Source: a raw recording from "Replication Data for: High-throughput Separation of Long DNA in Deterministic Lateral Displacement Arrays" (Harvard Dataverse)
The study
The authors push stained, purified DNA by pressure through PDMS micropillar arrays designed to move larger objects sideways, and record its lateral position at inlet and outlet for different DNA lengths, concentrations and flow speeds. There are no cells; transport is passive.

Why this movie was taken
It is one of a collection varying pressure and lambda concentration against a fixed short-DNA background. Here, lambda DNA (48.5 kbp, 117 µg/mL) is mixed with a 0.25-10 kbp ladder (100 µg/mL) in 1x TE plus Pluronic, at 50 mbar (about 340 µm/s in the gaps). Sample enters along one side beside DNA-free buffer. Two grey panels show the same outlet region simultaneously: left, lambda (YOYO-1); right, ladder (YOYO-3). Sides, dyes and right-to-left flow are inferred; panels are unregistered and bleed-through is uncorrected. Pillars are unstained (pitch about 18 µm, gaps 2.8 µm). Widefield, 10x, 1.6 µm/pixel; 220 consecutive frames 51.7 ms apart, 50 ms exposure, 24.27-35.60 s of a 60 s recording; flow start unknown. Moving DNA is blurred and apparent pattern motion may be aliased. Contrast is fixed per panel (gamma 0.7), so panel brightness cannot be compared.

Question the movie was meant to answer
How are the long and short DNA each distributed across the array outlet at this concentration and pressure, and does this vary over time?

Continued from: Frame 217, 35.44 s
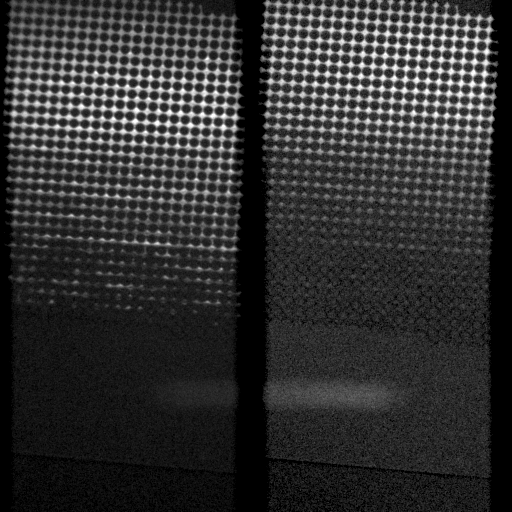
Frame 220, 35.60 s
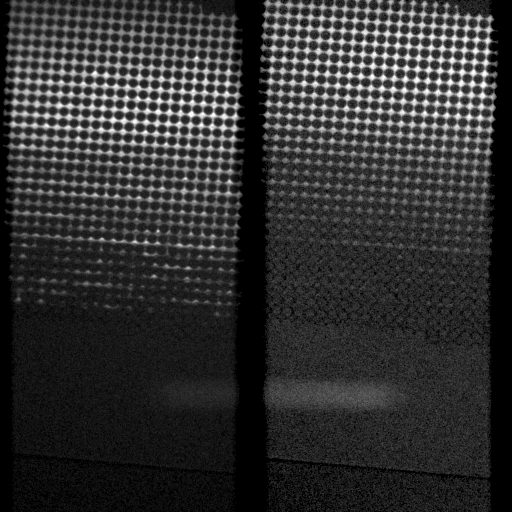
Lambda keeps loading the lane just outside its main band, while one nearby body crawls as its neighbours travel. The train there, still fed from upstream, now spans most of the view; a thin ladder-panel line follows the same lane, so the two signals remain coupled, as bleed-through would make them.

Just inward of that lane, a compact lambda spot dwells at one post between 35.50 and 35.60 s. It has not simply stopped: it has been slowing along this lane for over half a second, to roughly 60 µm/s, so it probably lies in the slow fluid beside the pillars, though friction with a post is possible. Over the full interval, packets a few rows outward advance about two pillars (roughly 200 µm/s). The second cluster on the lambda-poor side also continues slowly.

Nearer the DNA-free margin, the two- or three-lobed streak moves nearly three pillars (about 300 µm/s) while largely intact, faster than it had travelled before. Lane-dependent flow could explain this, but shape changes and aliasing make the estimate uncertain over so short a time. Lambda's peak and the ladder's fade-out hold.

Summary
Pressure drives purified DNA passively past pillars. In deterministic lateral displacement, small coils follow the streamlines, while objects above a critical size are bumped sideways along pillar rows. Sorting was already established at 24.27 s and held to 35.60 s. The ladder stayed concentrated at one side. Lambda peaked about ten rows inward, where ladder signal was still strong, and reached much closer to the opposite margin.

The changing part was lambda's outer fringe, where it travelled in compact bodies and long streaks, mostly keeping to their rows at about 100-250 µm/s (blur and aliasing make speeds approximate). Two bodies travelled abreast at 26.24-27.53 s, the fringe emptied and refilled by 28.98 s, a margin body split near 29.9 s, one packet lengthened by 34.77 s, and a nearly continuous train filled the lane beside the main band by 35.44-35.60 s. Throughout, other lambda crossed between lanes toward the ladder side, through gaps where it lingered about half a second. Entanglement probably helps hold packets together, but uneven upstream supply could also produce them.

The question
The movie answers this partly. At 50 mbar and this concentration, the ladder falls to about a third of its peak by midway and nears background two-thirds across. Lambda peaks a few rows deeper and extends almost to the far margin, so the two are displaced relative to each other but overlap broadly. The average positions of both bands stay within about a fifth of a row over the eleven seconds, and lane signal fluctuates by under a tenth in the main bands but by about 20-50% in lambda's fringe. In recordings with dilute lambda (3.7 µg/mL), lambda instead leaves clearly separated from the ladder, at 10 and at 100 mbar, so crowding probably weakens the sorting here. The ladder-panel signal that follows lambda in the fringe is about 10-20% of the lambda signal in both compact and long bodies, as bleed-through would give, though dye exchange is not excluded. Eleven seconds without the inlet cannot show slower drift, nor the cause of the fluctuations.

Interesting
Lambda packets often span more pillars than one molecule should and keep their length while travelling (24.27-25.20, 26.81-28.25 s). In the dilute recordings, signal in neighbouring pillar spaces is almost uncorrelated, so the streaks come with high concentration. They could be entangled clusters, which would displace as larger objects. I am fairly confident of collective transport, less of entanglement. Mixing two lambda colours and imaging the inlet faster would separate clusters from supply pulses.

Lambda links between neighbouring lanes stay at their posts while packets pass, and nearly all that can be resolved move toward the ladder side at roughly 20 µm/s (for example 29.0-30.4 s and 31.5-32.6 s). This fits slow leakage of streamline-following coils through gaps that carry about a fiftieth of a lane's flow, rather than snagging. I am confident of the direction, moderately so of the cause. Tracer beads smaller and larger than the critical size would test it.

Bodies in the margin lane crawl at about 95-150 µm/s, then accelerate to 230-300 µm/s where the outermost pillar row ends (28.3-30.8 s), and a strand entering there reached 430 µm/s. Local flow set by the array's edge is the likely cause. Single bodies on the lambda-poor side crossed at only about 100 µm/s, half the surrounding speed (25.6-29.0 s, and from 35.0 s); they may be clusters dragging on pillars. Mapping the flow with DNA-free beads would test both.

